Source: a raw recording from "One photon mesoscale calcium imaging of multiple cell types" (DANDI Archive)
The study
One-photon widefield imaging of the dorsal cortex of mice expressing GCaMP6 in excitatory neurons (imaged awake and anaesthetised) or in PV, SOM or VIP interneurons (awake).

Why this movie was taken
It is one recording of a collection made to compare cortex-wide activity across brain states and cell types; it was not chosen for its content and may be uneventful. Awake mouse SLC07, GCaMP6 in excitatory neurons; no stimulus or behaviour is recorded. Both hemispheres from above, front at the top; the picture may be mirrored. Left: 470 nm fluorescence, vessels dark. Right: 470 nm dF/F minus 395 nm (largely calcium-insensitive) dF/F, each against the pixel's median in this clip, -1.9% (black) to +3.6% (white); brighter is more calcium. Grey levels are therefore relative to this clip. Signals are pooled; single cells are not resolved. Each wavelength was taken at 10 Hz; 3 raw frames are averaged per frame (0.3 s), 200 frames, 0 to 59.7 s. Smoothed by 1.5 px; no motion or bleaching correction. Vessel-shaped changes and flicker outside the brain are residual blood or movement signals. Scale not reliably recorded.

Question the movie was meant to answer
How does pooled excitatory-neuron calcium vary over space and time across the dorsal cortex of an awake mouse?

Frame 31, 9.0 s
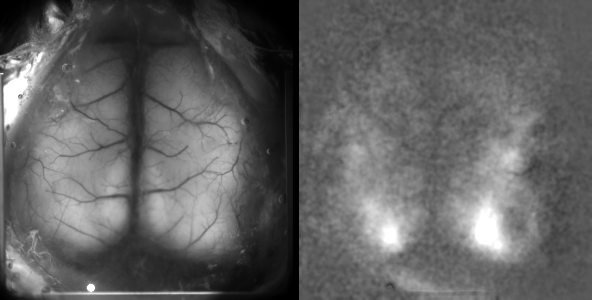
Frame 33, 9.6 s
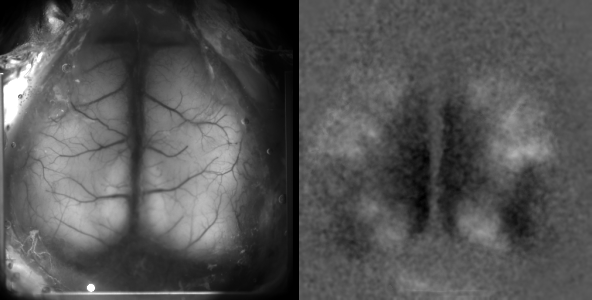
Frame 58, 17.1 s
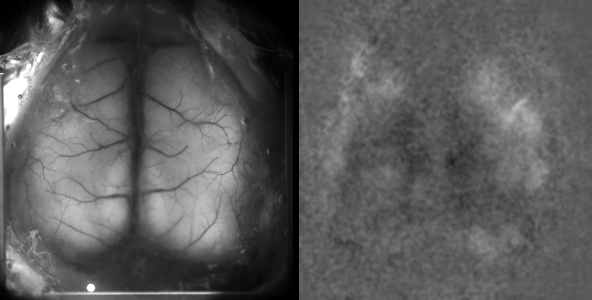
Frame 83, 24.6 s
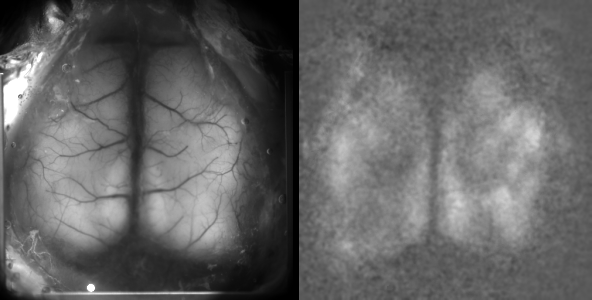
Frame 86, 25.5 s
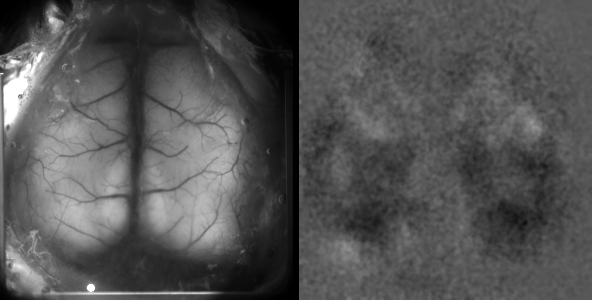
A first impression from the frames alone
The two strongest visual bursts seem to belong to one repeated sequence of areas, about 30 s apart. Seen: the bursts at 9.0 s and 39.0-39.6 s share several features. The same hemisphere leads the visual burst (8.4 s; 39.0 s) and its partner joins later. Anterolateral bands follow within about 1.2 s, much stronger on the leading side (10.2 s; 40.2-40.8 s). Retrosplenial bands are active roughly 2-2.7 s after the visual peak (11.7 s; 41.7 s in the notes). The lateral visual disc of the leading side is low in between (11.7 s; 40.8 s). A faint arc of signal behind the brain accompanies both (8.4-10.2 s; 38.4-40.8 s). The notes treat each step as a separate event. Inference: the whole chain may be one stereotyped programme, for example the cortical correlate of a particular movement, eye event or arousal transient, with a fixed left-right bias. The match is not exact: a strong limb somatosensory burst precedes only the second, and posterior suppression differs between them. With only two instances, coincidence is possible.

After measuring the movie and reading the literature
Two cortical activity bursts share one repeated sequence
In one resting mouse, the two strongest bursts in visual cortex, about 30 seconds apart, were each followed by a similar series of activity patterns across the brain surface lasting about 3 seconds, but this was seen only twice, in one minute of one recording, and its cause is unknown.

The decisive tests could not be run: there is no body or pupil video and no second awake clip of this mouse, and the simplest test, sliding the second event as a template over the clip, was not above surrogates. What follows rests on two events in one movie.

Of nine visual-cortex peaks, two are large, at 9.0 s and 39.6 s. Aligned on visual cortex alone they lie 30.6 s apart. At that lag the whole-cortex patterns match for about 3 s: visual burst, anterolateral band, dark or near-blank phase, then retrosplenial stripes. This is the best-matching pair of nine-frame stretches in the clip; none of 300 phase surrogates matched it. Outside visual cortex the post-burst match is 0.52, against 0.015 +/- 0.16 in 500 V1-aligned surrogates. These probabilities are optimistic: the surrogates are stationary and Gaussian, and the events were first noticed because they looked alike.

Several measurements narrow the claim. Only 6 of 12 regional traces match individually, posterior cortex matches weakly, the result weakens quickly with lag, and high-pass filtering loses the nine-frame but not the fifteen-frame pair. Of six weaker visual peaks compared, four are followed by nothing similar and two by a faint version. The left-right bias is not established: right visual cortex leads 5 of 9 peaks and the antisymmetric pattern hardly repeats. Retrosplenial and anterolateral peaks are frequent anyway.

The posterior arc is real. Its two largest excursions fall on the two bursts. Dark regions do not brighten and the image does not shift. In the same mouse anaesthetised, a similar signal follows the sinus and veins, so I infer a blood or pressure signal. Zero-lag removal of it leaves the match, but without the raw 395 nm channel a blood contribution remains open. Frame averaging and the clip-median baseline cannot copy an ordered pattern across 30 s.

Seen: two similar ordered events. Untested: their cause. The likeliest is the same kind of spontaneous movement or arousal transient occurring twice; arousal is reported to depolarise then hyperpolarise V1. A visual or light event reaching the eyes is not excluded. The nearest paper opened, PMC12871110, already describes recurring cortex-wide motifs at rest, including visual and retrosplenial ones. What remains is this longer order, twice, in one mouse. Recurrence of some pattern also exceeds surrogates in some other movies. Applying the template to the rest of this mouse's awake frames would decide.

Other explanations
1. Coincidence, or the ordinary lag structure after V1 activity: about 25%. For: N=2; events were picked by eye as similar; AL and RS peaks have 35-37% base rates; whole-clip template is within surrogates; lag sensitivity. Against: V1-aligned surrogates that keep linear lagged covariance, 0/500; a V1-lag model fitted elsewhere in the clip does not remove the match (0.60). Surrogates are Gaussian and stationary, so these p values are optimistic.
2. Residual blood or movement signal shared by both: about 10% as the main cause. For: vascular-looking arc, vessel-shaped changes in raw 470 nm, and the raw 395 nm channel is not in the file, so blood cannot be separated. Against: zero-lag regression on the arc leaves the match (0.64 to 0.66; lagged arc regression not done); areal patterns alternate within 0.3-0.6 s.
3. Light or visual event reaching the eyes: about 10% as the trigger. For: patterned V1 activity; plate edge brightens 1-2.5%. Against: dark image regions do not brighten, and the arc rises slowly. Not excludable.
4. REM-like occipital event: under 5%; file is labelled awake, no EEG; not testable.

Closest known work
Nearest opened: PMC12871110 (passages). Resting widefield calcium in mice is decomposed into recurring 1 s motifs, including retrosplenial (1), visual (8) and asymmetric ones, related to forepaw movement. Same: recurring cortex-wide sequences at rest. Left as new here: a roughly 3 s visual, anterolateral, retrosplenial order, seen twice, with a slow posterior vascular-looking signal; I did not see this order in the passages read.
PMC5883328 (opened by passages): arousal or running gives V1 depolarisation then hyperpolarisation; average filters from voltage imaging, not single events.
PMC11136495 (opened by passages): cortical ensembles aligned to twitch, whisk, walk and pupil behaviours; different imaging.
PMC5328594 (opened by passages): mesoscale motifs triggered on single-neuron spikes.
PMC8385384 (opened by passages): flow maps of spontaneous widefield bouts; a method.
PMC9653484 (opened by passages): visual and retrosplenial activation in REM sleep.
PMC7375907 and PMC3928052 (not in the collection; known only as citations in PMC12871110): motifs of spontaneous cortical activity.

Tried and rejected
- Unselected template, frames 129-143: not above surrogates.
- Fixed left-right bias: antisymmetric match weak; right lead in only 5 of 9 V1 peaks.
- Chain after every V1 peak: 4 of 6 weaker peaks show none, 2 show a faint one.
- High-pass: 9-frame pair lost, 15-frame pair kept.
- Brain motion and field-wide light leak: not detected.
- Posterior signal vs V1 in other movies: r 0.43 in anaesthetised SLC07 (sinus and veins), -0.02 in SLC02, 0.46 but p 0.11 in SLC11.
- NOT DONE, no calls left: arc regression at several lags; surrogates with the template test aligned on both V1 and arc.
- CANNOT BE DONE with this file: alignment to body or pupil video, separate 395 nm check, the other two-thirds of this run.
- Could processing make it? Averaging three raw frames, smoothing and the clip-median baseline blur order below 0.3 s and make dark phases relative, but cannot copy an ordered pattern across 30 s. The 395 nm subtraction could leave shared blood residue. A 60 s excerpt holding only two large bursts can overstate the rule.

